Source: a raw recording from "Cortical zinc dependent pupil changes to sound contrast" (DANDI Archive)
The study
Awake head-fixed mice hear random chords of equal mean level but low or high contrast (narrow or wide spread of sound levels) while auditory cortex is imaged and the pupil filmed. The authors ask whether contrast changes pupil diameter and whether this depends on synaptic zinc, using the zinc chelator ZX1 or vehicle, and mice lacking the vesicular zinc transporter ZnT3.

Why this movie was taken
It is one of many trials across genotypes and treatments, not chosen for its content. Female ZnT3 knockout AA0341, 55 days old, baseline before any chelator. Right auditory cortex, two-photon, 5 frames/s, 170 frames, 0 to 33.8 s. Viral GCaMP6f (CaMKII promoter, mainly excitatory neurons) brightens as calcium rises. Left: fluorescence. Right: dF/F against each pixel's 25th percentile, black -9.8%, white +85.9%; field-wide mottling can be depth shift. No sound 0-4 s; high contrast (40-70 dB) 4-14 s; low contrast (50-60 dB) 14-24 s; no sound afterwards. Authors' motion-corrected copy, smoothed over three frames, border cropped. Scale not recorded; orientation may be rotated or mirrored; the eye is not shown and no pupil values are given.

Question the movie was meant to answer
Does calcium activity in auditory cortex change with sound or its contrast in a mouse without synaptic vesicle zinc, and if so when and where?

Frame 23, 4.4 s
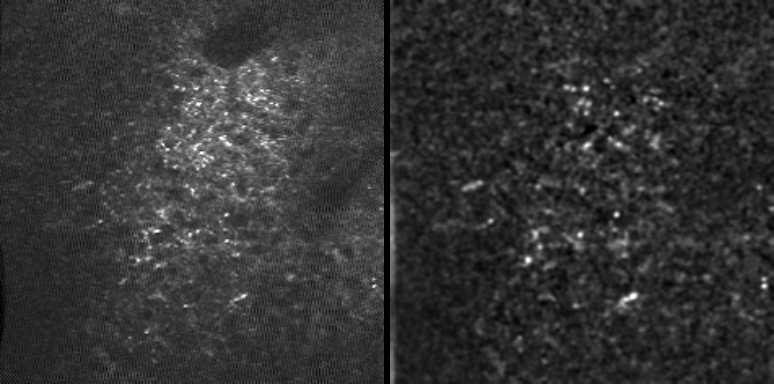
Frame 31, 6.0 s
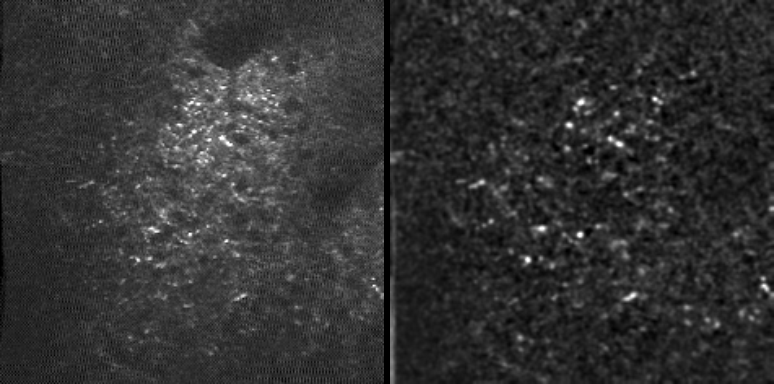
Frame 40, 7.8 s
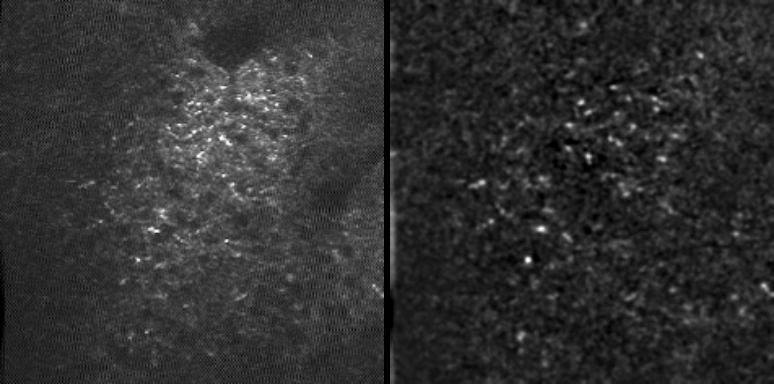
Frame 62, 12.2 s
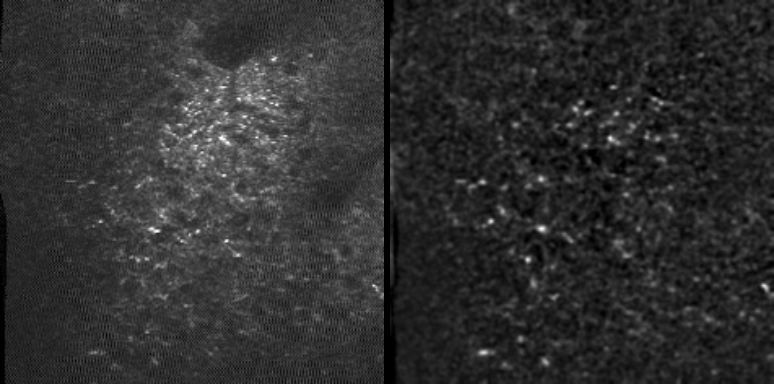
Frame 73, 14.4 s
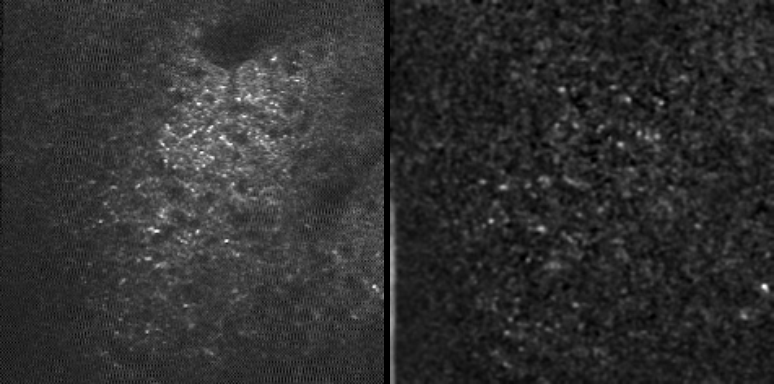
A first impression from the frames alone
A set of compact spots lasts through much of the high-contrast block and is largely missing under low contrast, although mean signal is unchanged. Seen: two lower-left spots and an oblique pair in the upper patch are lit by 4.4-4.8 s and recur at the same places in most sampled frames to about 12.4-13.4 s. They are faint by 14.4-15.4 s and mostly not seen at 16.4 s or later. The notes report that field mean does not change at the switch, but a mean can hide a change in which structures contribute. Inference: different chord statistics at equal mean level could recruit a different small ensemble. Caution: some members weaken before 14.0 s, and slow depth drift around 13-16 s would look the same.

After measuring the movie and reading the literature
Spots follow sound; contrast effect not shown
In one trial from one mouse lacking synaptic zinc, many small bright spots in auditory cortex lit up when sound began, but they faded at different times and did not clearly change together when the sound's contrast changed.

No clear loss of spots is tied to the contrast switch in this trial, and the test that could separate contrast from time in sound, reversed-order trials in the same field, cannot be run here. A depth reference and pupil trace are also missing, so cause is untested.

What is seen is a response to sound. Of 166 spots chosen without using the sound blocks, 107 brighten at onset and 78 dim at offset, but only 60 do both. Spots selected from block averages rise with a median half-time of 4.2 s and fall at 24.5 s. The silent patterns before and after resemble each other. None of five other movies shows so clear an on/off pattern.

The first reader's spots are real, for example 59 % dF/F against a silent SD of 4.5 %, and all eight named spots are lower just after 14 s. They do not leave together. One falls near 12.3 s and later returns, another declines until about 18 s, and two are back at 24-28 % in low contrast. Field mean is equal at 3.5 and 3.6 %.

At 14 s, 28 of 166 spots drop and 22 rise. Drops exceed the median pseudo-switch (16), but peak earlier, at 12.8 s, with 37. The pattern boundary test finds sound onset and offset and gives p 0.24-0.28 at 14 s. My first version favoured 14 s only because that was the window centre. Several measures lean towards contrast: quarter-by-quarter correlation is lowest across the switch, 0.77 against 0.91 and 0.83, change points cluster at 14-15 s, and one pixel model breaks best at 14.6 s, though others choose 18.6 s. Also, four of five other movies brighten around 14 s in both switch directions. That is a rise, which this movie lacks, and its cause is untested.

The most likely account is sustained sound-evoked calcium that fades or fluctuates differently between structures. That it is calcium in neurites is inferred. The chief technical rival is a reversible depth shift during sound: 17-23 silence-lit spots vanish and return, and dark holes match less well between silence and sound than between silences. More gains than losses and separate time courses argue against it.

The nearest work opened describes contrast gain control to switching chords in mouse spikes, with time constants of tenths of a second. Sound responses in ZnT3 knockouts have been imaged. The source paper could not be read.

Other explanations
1. Contrast-driven change of ensemble at 14 s: about 0.12. For: change points of epoch-selected spots peak at 14-15 s (20 of 78, 16 drops); 28 of 166 unselected spots drop, above the pseudo-switch median of 16; neighbour-quarter correlation is lowest across the switch; pixel model with quadratic drift breaks best at 14.6 s; 4 of 5 other movies brighten at the switch, though that is a rise and not the proposed loss. Against: drops peak at 12.8 s, before the switch; unselected step size ranks 35/80; spot models break best at 21.8, 18.8 or 18.6 s by drift order and pixel models with linear or cubic drift at 18.6 s; boundary test p 0.24-0.28. 
2. Pure time-in-sound adaptation: part of the best explanation, not separable here. 
3. Reversible depth shift while sound plays: about 0.15. For: 17-23 spots lit in silence vanish in sound and return; silent patterns match (patch r 0.95), and hole pixels correlate 0.82 silence-high against 0.91 silence-silence. Against: gains outnumber losses (983 vs 221 pixels beyond 12 %), spots have separate time courses (first component 36 % of variance), fall takes about 1 s. Border width correlates -0.32 with the spot signal over the trial and -0.22 within sound: weak but not nil. 
4. Slow depth drift at 13-16 s: about 0.08; would move spots together, but 28 drop while 22 rise and losses run from 9 to 18 s. 
5. Sound-locked arousal or movement: open, untested.

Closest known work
Nearest opened: PMC10412650 (passages): mouse auditory cortex and low/high contrast DRC switches. Same: the switch design and stimulus family. Differs: spikes, and gain time constants of tenths of a second rather than fading over seconds. 
PMC3133688 (passages): ferret cortex rescales gain with DRC contrast, 25 ms chords; discusses separate contrast-tuned neurons versus gain change; no imaging or zinc. 
PMC6230796 (passages): contrast gain control in mouse auditory cortex, multi-unit recording. 
PMC5876454 (passages): ZnT3 knockout auditory cortex still responds to sound in calcium imaging; tests single sounds, not contrast switches. 
PMC7318612 (first passages): axial shifts alter signals of small structures such as synapses; supports rival 3. 
PMC2214813 and PMC13725235 (abstract openings only): sound response subpopulations, and onset, sustained and offset responses in awake auditory cortex. 
Left as new: only a single-trial description of spot-by-spot time courses over 20 s of chords in this genotype.

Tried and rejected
A boundary test on window-centred correlations ranked 14 s first in 3 of 6 movies. Rejected because removing the mean of a 5-23 s window makes slow drift reverse sign at its centre, 14 s. Replaced by lag-matched squared distances with off-centre windows and a phase-random null, with sound onset and offset as positive controls. Counts of high- vs low-preferring spots are not used as a test because selection by block produces a step. Vessel area returned 0 in all epochs, uninformative. Border width is only a weak motion proxy. Pooled switch brightening in other movies is reported but not interpreted: motion and arousal are untested there. 
Processing: the file is already motion-corrected, 3-frame smoothed and displayed as 25th-percentile dF/F. That baseline comes mostly from silence, so it favours sound-on spots in the display. I used the linearised fluorescence panel for traces; three-frame smoothing blurs times by about 0.2 s and cannot create steps at 4 and 24 s. Averaging within blocks can create an apparent loss at 14 s, which is why block averages are not the test.

